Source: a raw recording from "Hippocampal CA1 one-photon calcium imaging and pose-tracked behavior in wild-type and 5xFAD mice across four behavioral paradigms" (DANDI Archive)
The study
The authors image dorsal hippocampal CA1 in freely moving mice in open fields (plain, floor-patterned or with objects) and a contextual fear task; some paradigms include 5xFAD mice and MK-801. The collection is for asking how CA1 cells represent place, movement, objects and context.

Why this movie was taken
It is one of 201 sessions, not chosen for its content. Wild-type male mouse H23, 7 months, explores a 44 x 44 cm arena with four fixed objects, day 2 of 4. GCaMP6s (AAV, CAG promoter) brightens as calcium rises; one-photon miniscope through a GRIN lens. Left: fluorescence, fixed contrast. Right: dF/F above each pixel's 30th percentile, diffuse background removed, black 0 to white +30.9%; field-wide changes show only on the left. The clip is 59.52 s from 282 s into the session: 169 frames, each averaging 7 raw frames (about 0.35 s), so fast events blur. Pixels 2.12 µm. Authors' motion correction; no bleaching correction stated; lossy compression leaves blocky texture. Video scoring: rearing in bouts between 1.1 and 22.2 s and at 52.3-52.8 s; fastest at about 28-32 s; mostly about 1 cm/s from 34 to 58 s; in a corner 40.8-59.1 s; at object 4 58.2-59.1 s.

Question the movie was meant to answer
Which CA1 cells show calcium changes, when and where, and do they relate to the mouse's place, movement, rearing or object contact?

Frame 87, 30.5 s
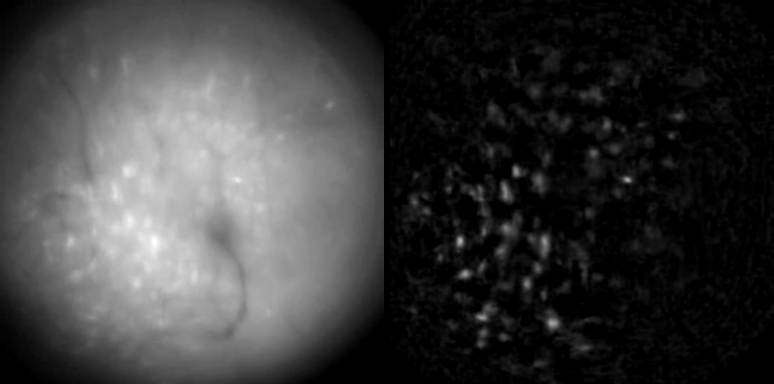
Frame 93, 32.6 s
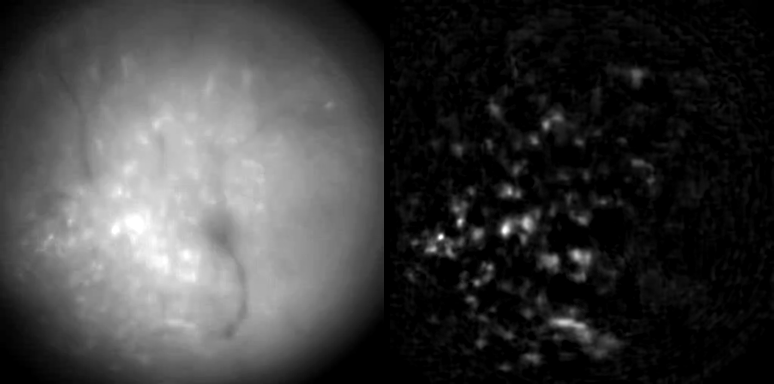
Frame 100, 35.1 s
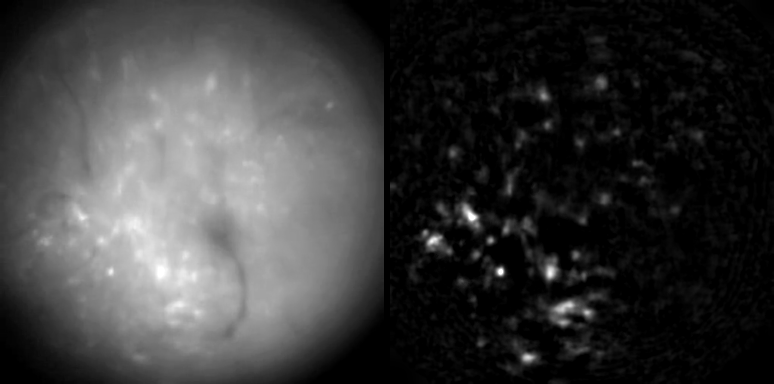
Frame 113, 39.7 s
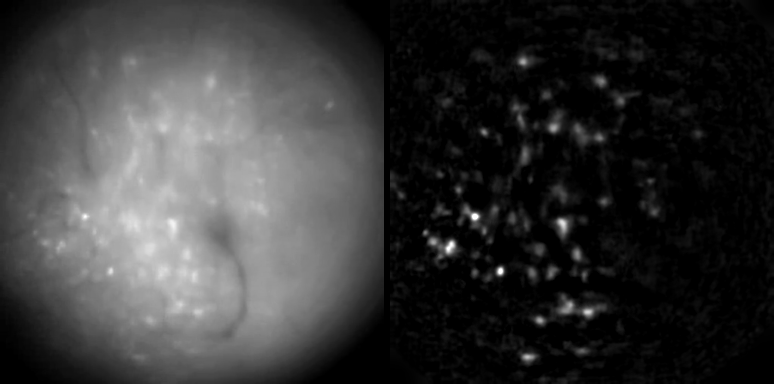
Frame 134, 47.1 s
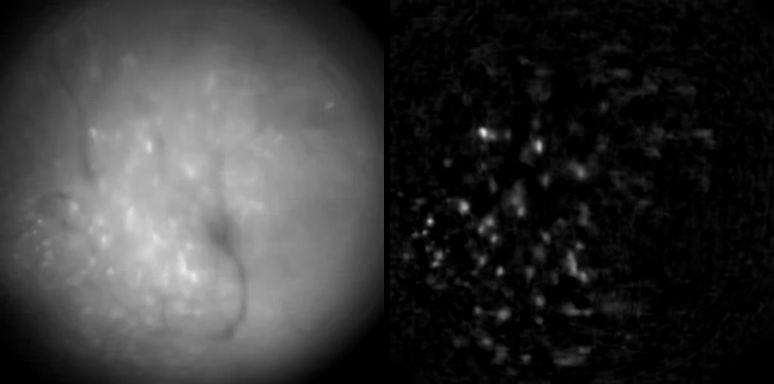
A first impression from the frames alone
Abrupt, lasting replacement of the active set at about 32 s. The frames show a sparse pattern at 30-32 s, then a largely different set at 32.6-35.4 s that persists for seconds. The summary puts persistence across this point at about a fifth of sites, against 40-55% between other blocks. The vessels stay in register. A step change in which cells are active, as the mouse reaches the wall and stops running, could be a switch of hippocampal state or map segment. A depth or tilt step confined to the patch would mimic it, and different fine structures do become visible afterwards.

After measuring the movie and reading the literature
Active hippocampal cells change after a fast run
In one of six clips, as a mouse ended its fastest run at a wall, a largely new set of spots in its hippocampus lit up within about a second and stayed different for the remaining 27 s; the likeliest, untested, cause is that the mouse was now in another part of the arena.

What cannot be tested comes first: no coordinates are given and no return to the old place is identifiable, so neither the place explanation nor the reader's refutation test (old cells coming back) can be checked. This is one event in one clip.

The observation holds, with corrections. At 32.2-32.6 s, as the mouse ended its fastest run and reached a wall, pattern similarity fell to its lowest value (0.14-0.17; median 0.45) in the processed panel, with a matching dip in raw fluorescence. Patterns on the two sides are uncorrelated (0.009, against 0.253 within sides). Of 236 sites, 142 were active before, 92 after and 26 in both; 7 of 29 persisted across the step, against 17 of 48 to 37 of 63 at other edges.

But only the arrival was abrupt. The old set had been fading since about 15 s, with no burst of offsets, and an onset burst of similar size occurred at 11 s. The change was field-wide, not confined to the dense patch.

Is it optical? Vessels stayed in register, spot width was steady and quiet-texture contrast did not fall. However, a texture correlation that first looked reassuring failed its blur control and is withdrawn, and some vessel edges changed, in mixed directions. A small tilt or depth step is unlikely but open.

Processing contributes. Averaging seven frames blurs event timing, slow GCaMP6s decay inflates persistence within blocks, and the percentile baseline is computed within this clip. The excerpt ends before any return, so 'lasting' means 27 s. The raw panel shows the step, so these do not create it alone.

Is it a run-to-stop switch? Probably not as main cause. At 24-28 s the mouse was equally slow by a wall, yet the pattern resembled the run (0.35), not the later slow period (about 0).

Ordinary place coding fits best, by inference. Two earlier corner visits resembled the first (0.49, 0.39), a fourth only weakly (0.14); the late corner stay resembled none of the four. CA1 turnover with position and boundaries is known (PMC9616721), as is location coding across stops (PMC5576488; PMC13400744). Against it, similarity fell further than path length predicts (0.06 against 0.29), though path is not displacement, and the path link is weak in other movies.

None of five other movies has so strong a lasting split; all five have short-lived steps of comparable size. No source paper was found. Full-session tracking would decide. Low interest.

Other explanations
1. FOCUS OR TILT STEP (about 12%). Unlikely, not excluded. My texture correlation across the step (0.86, against 0.85-0.89 between other neighbours) is NOT evidence on focus: its positive control failed, since 1-3 px added blur left it at 0.85-0.87. What does respond to blur: texture contrast rose from 2.24 to 2.35, within the range of other blocks (2.19-2.44), where 1 px blur would lower it 6%. Spot half-width 3.53 to 3.47 px. Vessel shift 0.1 px or less. Against me: vessel edges changed, trunk -4% (about 0.9 px of blur), upper-left vessel -15%, ring +7%, absolute-step ranks 0.92, 0.97, 0.83; opposite signs are what a small tilt could give, though nearby activity also alters them. Left-edge spots narrowed slightly (3.30, 3.24, then 2.96 px). A small depth step that changes visible cells without blurring vessels remains possible.
2. SWITCH OF STATE, run to stop (about 10%). For: timing, and field brightening (patch mean 147 to 155). Against: the equally slow 24-28 s period carries the old-side pattern.
3. REMAPPING beyond ordinary place fields (about 8%). For: low similarity for the path covered. Not required.
4. DISPLAY, COMPRESSION OR BASELINE ARTEFACT as sole cause (about 2%). The left panel, without the percentile baseline, shows it too.

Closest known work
Nearest: PMC9616721 (Tanni 2022, passages opened): rat CA1 place-cell population changes with position, at a rate matching the visual scene; more, smaller fields near walls. Same: turnover driven by place and boundary. Differs: rats, electrophysiology, averages rather than one event.
PMC5576488 (Yu 2017, passages opened): rat CA1 keeps a continuous spatial representation through stops, movement and immobility cells overlapping for seconds. Same: run-to-stop and location coding at rest. Differs: electrophysiology, reward task.
PMC13400744 (2026, opening passages): CA1 place cells keep encoding location in awake immobility, head-fixed mice.
PMC8775446 (2022, passages opened): one-photon CA1 imaging in exploring mice; population activity reconstructs a circular track; cites maps switching within a session.
PMC5575492 (listing only): model of map flickering after a cue switch; no such switch here.
Left as new: nothing established; only one unexplained excess over path length, untested for displacement.

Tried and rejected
Quiet-pixel texture correlation as a focus test: withdrawn, because added blur did not lower it.
Static-landmark Gaussian fit: failed in most frames.
Day-1 segregation of the same sites: almost none (within minus across 0.011-0.019, against 0.534 on day 2; null 97.5% 0.011-0.012), which weakly argues against two recurring planes; but cell identity was not verified and 80% of random pixels also counted as active. The day-2 value is circular, as sets were chosen there.
Strict 16-site survival: low but not unique.
Path-matched comparison: suggestive, but path is not displacement.
Display artefact as sole cause: rejected, left panel agrees.

